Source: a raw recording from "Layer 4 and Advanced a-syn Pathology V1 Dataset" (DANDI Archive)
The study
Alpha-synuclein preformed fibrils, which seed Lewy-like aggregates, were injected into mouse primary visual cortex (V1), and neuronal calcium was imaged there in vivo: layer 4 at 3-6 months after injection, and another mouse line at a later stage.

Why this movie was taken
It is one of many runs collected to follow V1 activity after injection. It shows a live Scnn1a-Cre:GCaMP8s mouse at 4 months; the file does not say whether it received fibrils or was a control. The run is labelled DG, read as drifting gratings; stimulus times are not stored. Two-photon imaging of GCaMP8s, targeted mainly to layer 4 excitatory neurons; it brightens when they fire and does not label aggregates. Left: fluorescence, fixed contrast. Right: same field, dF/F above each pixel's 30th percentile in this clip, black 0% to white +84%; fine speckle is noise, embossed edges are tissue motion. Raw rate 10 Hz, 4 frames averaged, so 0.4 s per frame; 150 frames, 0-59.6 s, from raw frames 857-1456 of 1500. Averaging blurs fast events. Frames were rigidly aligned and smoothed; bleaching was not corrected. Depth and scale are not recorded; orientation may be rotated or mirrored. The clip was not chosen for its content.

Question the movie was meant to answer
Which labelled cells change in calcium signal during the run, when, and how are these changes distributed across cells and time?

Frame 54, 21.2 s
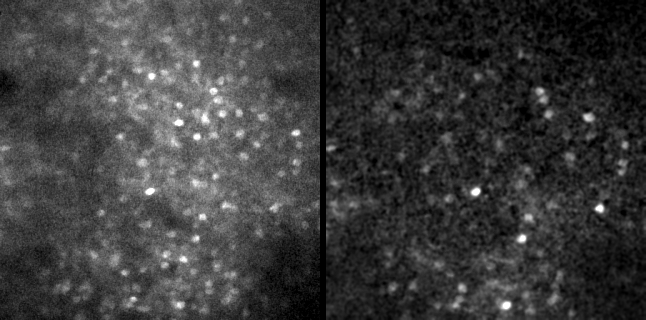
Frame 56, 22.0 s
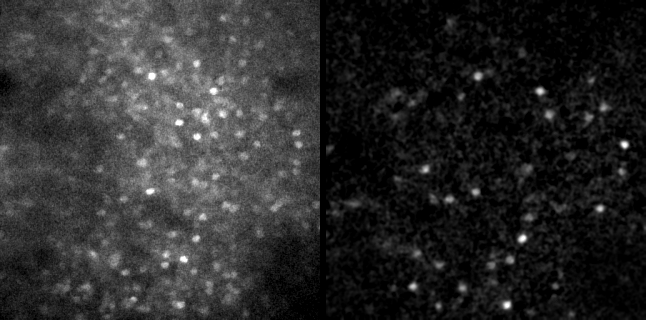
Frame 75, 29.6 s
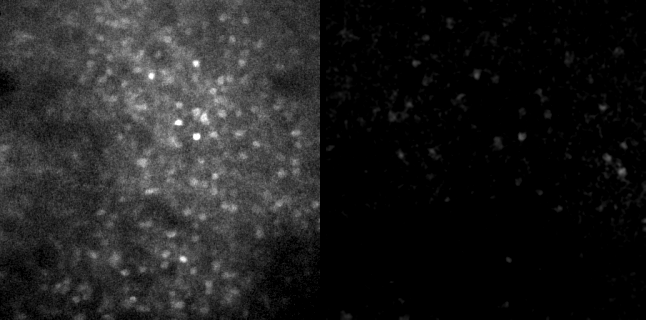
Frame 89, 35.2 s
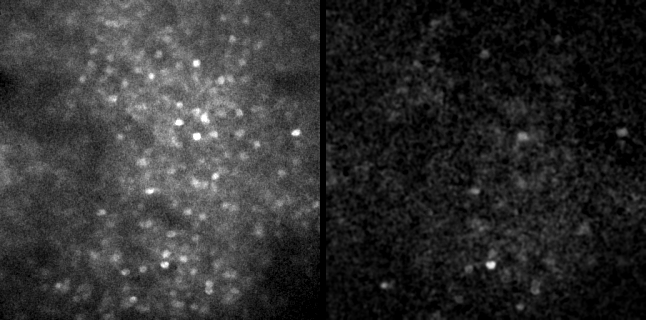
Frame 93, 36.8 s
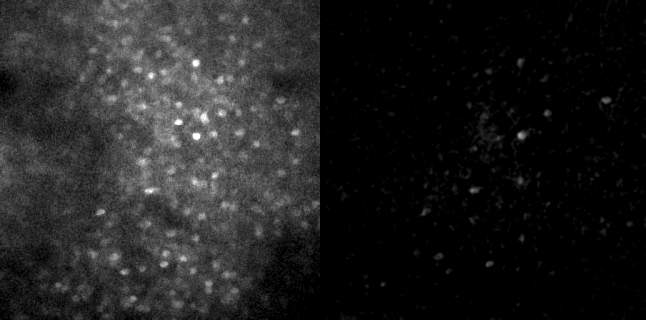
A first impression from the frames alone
Background swings are often opposite in upper and lower tissue, with nearly straight boundaries. Seen: at 15.2 and 42.4 s the upper field is dark while the lower is raised; at 28.8-29.6 and 54.4 s the lower field is dark while the upper is raised, and at 29.6 s the change runs almost straight across the field. Uniform neuropil drive would not readily do this. Inference: alternatives are brain tilt, excitation or detection changing along the slow scan axis, or a retinotopic or travelling neuropil wave. The proportional rise at 37.6 s in dim and bright tissue would also fit a gain change. This weakens the notes' reading of most swings as widespread neuropil activity, although sharp somata argue against a large depth change.

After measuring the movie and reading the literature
Two halves of the field partly brighten separately
In one mouse visual-cortex recording the background glow of the upper and lower halves mostly rises and falls together, but a smaller part differs between them across a broad, soft border, and this movie cannot tell whether nerve activity or optics is the cause.

The cause is not settled: the deciding data (10 Hz frames, z-stack, second colour, stimulus times) are absent, and the somatic test failed once gain was controlled.

What is seen. The first reader saw the background of this field swing oppositely above and below a nearly straight line. With cell bodies masked, an upper/lower difference is certain: SD 4.1% against an error below 0.2%, and the second spatial mode at 9.7% of variance. It rides on a larger common swing (69.5%; the halves correlate at 0.79). Truly opposite frames are few: 4 to 9 of 150 by baseline, 6 of 150 after detrending. Of five named moments, 15.2 and 42.4 s are opposite; 28.8 and 54.4 s depend on the baseline; at 29.6 s both halves fall, the lower more, and the panel's black floor makes it look like a switch. The border is level but soft, half-width 52-131 px, and its row moves between events.

Tissue or optics? A fixed fault along the scan should recur. Strong-gradient episodes are near vertical in 13 of 14 here, but in 0/9, 0/11, 6/14, 0/7 and 1/11 in five other movies. A field-specific axis suits tissue, or optics particular to this field. Sideways misalignment and blur are too small. Axial tilt is not excluded: the difference correlates weakly with relative strip shift (0.34) and template match (-0.27), although fine structure survives the events.

Simple gain would scale every cell's excess by 1; the median is 0.78 in 245 cells and 0.50 in quiet ones, with wide scatter. Neuropil added over silent cells would give 0. The data lie between. Active cells favoured the brighter half, but a gain-invariant ratio lost this, simulated gain sometimes matched it, and only 57% of 87 lower cells had the expected sign. Vessel shadows scale with their zone, fitting both readings.

The reader was right that one uniform drive is insufficient and that optical and tilt causes remain. The claim that this weakens a neuropil reading goes too far, since regional neuropil needs only partial independence. I favour regional neuropil on a shared swing at about 45%, inferred; partial-field optical change, including blood occlusion, 30%; tilt 15%.

The nearest opened paper, PMC5519560, shows V1 neuropil strongly shared and declining with distance; PMC12119086 shows uneven blood effects on two-photon signals. Only a single-field example is new. No source paper was found, the record is silent, and injection status is unknown, so nothing here bears on synuclein.

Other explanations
1. Multiplicative optical change over part of the field (blood occlusion, illumination or collection), about 30%. For: dI/I nearly flat across brightness at 37.6 s (0.22-0.24) and roughly so at 29.6 s (-0.10 to -0.16); static fine structure scales with background (0.71-0.80; difference on difference 0.84, r 0.73); vessel shadows scale; gain-invariant somatic test null. Against: quiet-cell slope 0.50 and wide scatter; swings within 0.4-0.8 s are fast for blood volume (established knowledge).
2. Tilt or axial motion, about 15%. For: the difference correlates with relative y shift between strips (r = 0.34) and with upper-minus-lower template match (r = -0.27). Against: template match stays 0.87-0.93, is unrelated to |difference| (-0.07), and does dip around frames 10-13, where frame 13 is visibly blurred; sideways shifts of up to 1 px or blur give at most 0.5%, and a 3-px shift 1.5%, against a 4.1% SD. No z-stack, so a small tilt is untested. Frames 11 and 13 are suspect as events.
3. Gain changing along the slow scan axis, about 5%. For: gradients align with the picture's vertical. Against: not dominant in five other movies; (lower-upper) against rate of change gives -0.067 s, r = -0.14, where a row delay predicts about +0.05 s. The displayed scan axis is not recorded.
4. Travelling wave, about 5%. Upper-lower correlation peaks at zero lag (0.74; +1 frame 0.50, -1 frame 0.37), but 0.4-s averaging would hide a fast wave.

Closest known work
Nearest: PMC5519560 (opened, passages): V1 layer 2/3 neuropil during gratings is highly correlated over the field and correlation declines gently with distance (abstract: about 11% at 200 um). Same: dominant common mode with regional decline. Differs: layer 2/3, OGB/GCaMP6s, no opposing halves in the passages read. What is left as new is only a single-field example with one dominant axis.
PMC12119086 (opened, passages): GFP shows spatially uneven, blood-related two-photon signal changes, often comparable with those of activity sensors. Supports rival 1; no half-field border in the passages read.
PMC8632658 (opened, passages): waves motivate the method; signals described there are averaged over the scan box. PMC8643497 (opened, passages): fibril-seeded mice, more activity and whisking-related correlation of cells in somatosensory cortex; neuropil treated as contamination. PMC7318612 (not opened, abstract): axial motion artefacts.

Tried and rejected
Projection, averaging and excerpting: the contrast is in the left-panel intensities, so the dF/F panel did not create it, but its 0% floor exaggerates opposition at 29.6 s. Four-frame averaging (0.4 s) can hide waves and sub-frame motion and was not undone. Rigid alignment error or blur is too small. The clip is a 60 s excerpt of a 150 s run with baselines taken within it, which changes the count of opposite frames (4 to 9). Saturation 0.1% of pixels.
Somatic activity as proof of neural origin: positive at first, not kept because of checks.
Same-mouse movie other6: a 213-px vertical shift matches two vessel shadows (z = 11; overlap r = 0.38), suggesting adjoining tissue at another depth or focus; the overlap covers only the upper third here, so it cannot test the border.

